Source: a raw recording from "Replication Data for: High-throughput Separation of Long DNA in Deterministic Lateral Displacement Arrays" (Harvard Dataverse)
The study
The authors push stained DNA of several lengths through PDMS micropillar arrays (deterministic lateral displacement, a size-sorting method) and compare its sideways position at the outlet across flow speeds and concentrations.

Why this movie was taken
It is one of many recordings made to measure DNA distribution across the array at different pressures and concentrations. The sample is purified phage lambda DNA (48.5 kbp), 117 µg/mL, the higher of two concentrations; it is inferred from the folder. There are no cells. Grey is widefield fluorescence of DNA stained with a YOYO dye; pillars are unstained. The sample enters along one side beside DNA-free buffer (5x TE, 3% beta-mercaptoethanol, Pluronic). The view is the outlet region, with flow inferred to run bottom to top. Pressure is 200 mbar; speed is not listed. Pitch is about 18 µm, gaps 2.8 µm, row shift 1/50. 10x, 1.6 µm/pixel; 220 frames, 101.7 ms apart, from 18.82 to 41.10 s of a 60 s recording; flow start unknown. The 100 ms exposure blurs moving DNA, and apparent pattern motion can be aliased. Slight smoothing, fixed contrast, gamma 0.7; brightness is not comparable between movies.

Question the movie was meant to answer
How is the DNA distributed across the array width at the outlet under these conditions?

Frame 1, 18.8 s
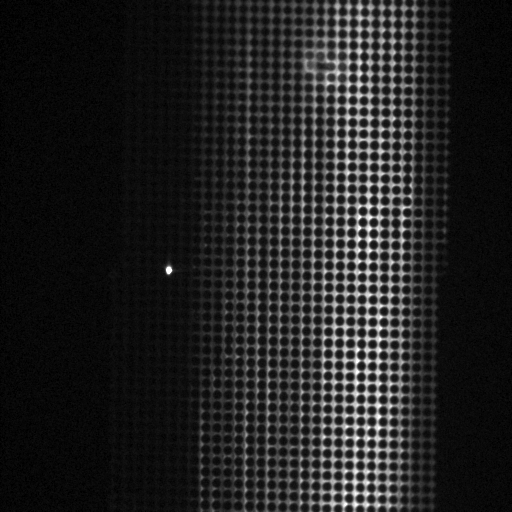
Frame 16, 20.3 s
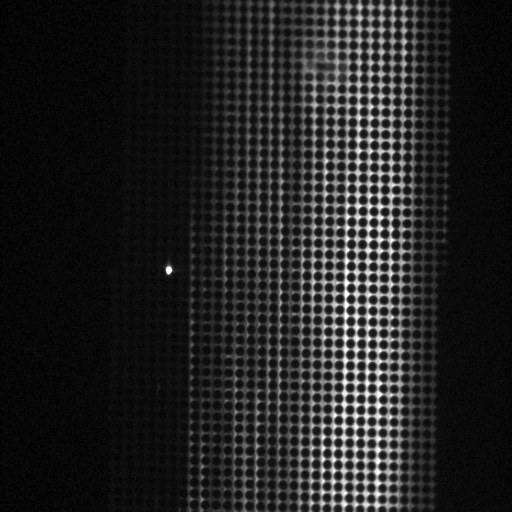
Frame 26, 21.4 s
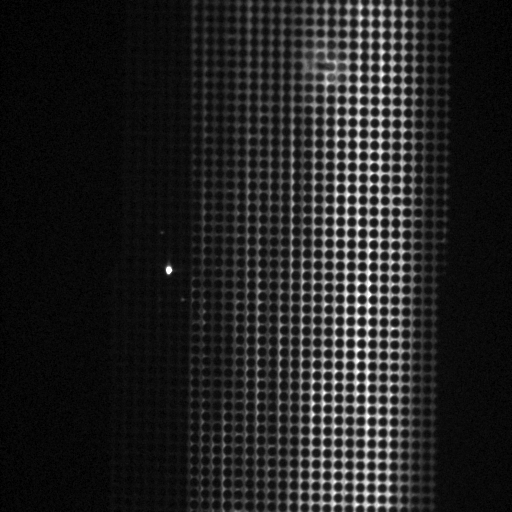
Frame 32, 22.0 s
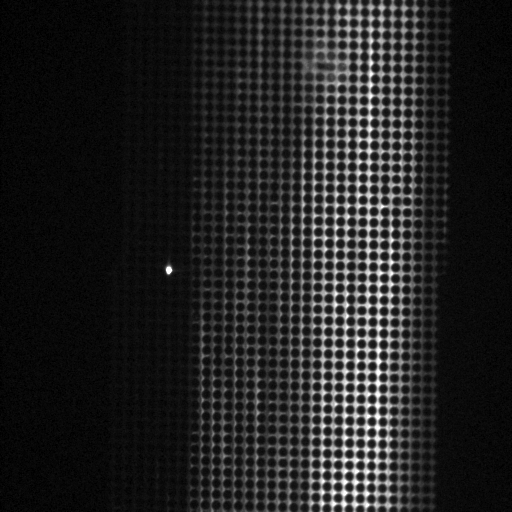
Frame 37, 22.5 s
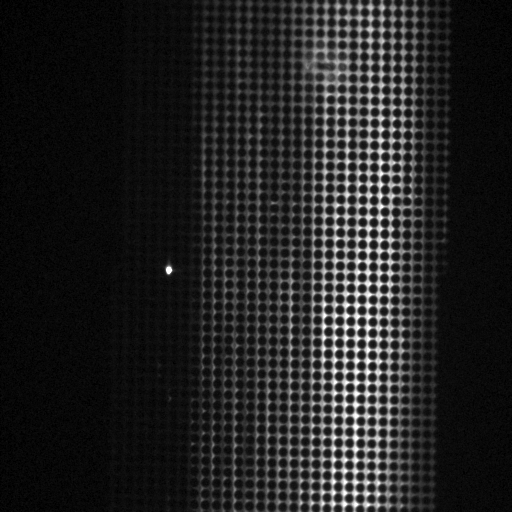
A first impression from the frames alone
The apparent independence of core and edge may be a travel-time delay. Seen: core flank and border change almost independently at any one moment. Inference: at 0.5 and 0.75 mm/s the core falls behind the shoulder by about 0.7 s for every millimetre travelled. A single upstream disturbance affecting both would therefore reach the outlet at different times and look unrelated without a lag correction. The best-matching lag would even estimate how far upstream the parcels were shaped, and so help separate an inlet supply problem from elastic flow arising within the array.

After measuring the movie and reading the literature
No travel-time delay found linking DNA core and edge
The dense core of the DNA stream really does travel more slowly than its thin outer edge, but sliding one signal in time against the other gave no reliable link between them, and this 22-second film could only have revealed a strong one.

In this movie lambda DNA leaves a pillar array as a bright, dense core with a thinner shoulder displaced to one side. The first reader noted that core flank and outer border vary almost independently, and proposed that this is only a delay: the core is slower, so one upstream disturbance would reach the outlet at two different times.

What limits the answer comes first. The 60 s recording was not available, and the 22 s excerpt holds only some 19-37 independent samples. The open lag scan recovered just 1 of 10 within-stream control pairs. A moderate common source at 200 mbar cannot be dismissed.

The premises hold. At the same moment border and core flank are uncorrelated (r 0.02-0.11). The core moves at 0.53 mm/s against 0.76-0.81 in edge and shoulder, with a sharp step at the flank, a delay of about 0.6 s per millimetre. The core is slower in 3 of 3 concentrated movies and 10 of 10 time blocks; the one trackable dilute movie shows no consistent difference. Greater resistance of concentrated DNA is a natural reading, but its cause was not tested.

The hidden link does not emerge. None of 24 scans was significant after counting lags. Lags predicted from the 23 mm device length failed in 8 of 8 tests here and 3 of 3 at 1000 mbar. At 1000 mbar that test would usually have caught a common signal with 30% of the variance; in the main movie it needed 60-70%. One apparent hit, flank ahead of edge by 2 s, passed 4 of 4 tests at first, but has the wrong sign for a travel delay and weakens with more surrogates, other detrending or other columns. A bump near 7 s fits the device length but is not significant.

The reader's decisive check would mislead. If two unrelated streams move at different speeds, any chance correlation peak drifts along the view much as a true one would: simulated independent streams gave peaks near |r| 0.5 and a drift of 4 frames against 3.8 predicted. Only the height of the peak in a longer record can decide.

Averaging over rows and 100 ms exposure blur fine detail but cannot create the speed difference; excerpting could hide a weak link.

The source paper reports stream instabilities for longer DNA. The nearest opened paper, PMC10893274, ascribes stripes at lower speed to inlet supply and focusing, and describes sparse arrays synchronised along the flow but not laterally. The speed difference is real; the delay explanation is unsupported, and these tests favour neither inlet supply nor elastic flow within the array.

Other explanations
1. Common upstream disturbance separated by travel-time delay (the finding): about 12%. For: the delay per mm is real; smoothed edge, shoulder and flank patterns keep r 0.91-0.97 over 0.72 mm, so memory over many mm is possible; edge-flank has r 0.35 at 6.9 s, near the 6.6 s predicted. Against: that bump has p 0.11-0.17, other peaks of equal or greater size lie at the wrong sign, and the more powerful 1000 mbar test is negative.
2. Flank leads edge by 2.0 s (r 0.47): about 5% as a real link. For: 4 of 4 tests in a check gave p 0.005-0.015, at two heights, and both halves give r 0.47 and 0.40. Against: wrong sign for a travel delay, since the slower stream leads; with 2000 surrogates p rises to 0.04-0.21, and with other edge or flank ranges it weakens and the second half often falls to zero or below.
3. Common source scrambled by column switching and dispersion before the outlet: about 15%. For: unsmoothed core correlation falls from 0.94 to 0.54 over 0.72 mm. Against: smoothed core keeps 0.80-0.95; not directly shown.
4. Stage motion, lamp drift or repeated frames making or hiding the link: under 3%.

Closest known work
Nearest: PMC10893274 (opened, passages), same laboratory's pillar arrays. Same: vertical stripes at lower speed, put down most likely to sample concentration fluctuations plus viscoelastic focusing in the inlet channels; sparse arrays synchronised along the flow but not laterally. Differs: other array designs; no core/edge speed or lag analysis found.
PMC9611613 (opened, passages): same archive and device; reports lateral and lengthwise stream instability, but for T4 DNA at higher speed and without core/edge timing.
PMC10603618 (opened, passages): waves generated at the inlet of a triangular-pillar device can dissipate before the outlet. Differs: triangular pillars, waves.
PMC6412290 (abstract only): multi-stream elastic turbulence; not a pillar array.
Left as new: only the measured speed step between core and shoulder and the absence of a detectable lagged link, both modest.

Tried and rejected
- The proposed check 'best lag grows along the view' does not discriminate: two simulated independent streams with the measured spectra and speeds give a median maximum |r| of 0.52 and lag growth of 4 frames (IQR 3-4; predicted 3.8), 87% within +/-2 frames.
- In the real data, growth of all peaks above 0.2 scattered from -8 to 11 frames, mean 2.4; circularly shifted pairs gave mean 0.9, SD 5.7. Peak tracking was too noisy to decide.
- Neighbour-column lags as a local measure of upstream distance: shoulder neighbours of equal speed also show lags, and measured slopes usually disagree with the speed difference (e.g. 300-311 px: -0.36 vs +0.22 frame/band), so no distance was derived.
- 50 mbar cannot test a device-length lag: (6.41-5.15) s/mm x 23 mm is about 29 s, longer than the excerpt.
- By column, speeds at 50 mbar are noisy: outer columns at 156-179 px gave 4.9-8.2 frames per band. At 1000 mbar the fastest are the outermost few columns and a stripe.
- A check returned nothing; rerun as a check.

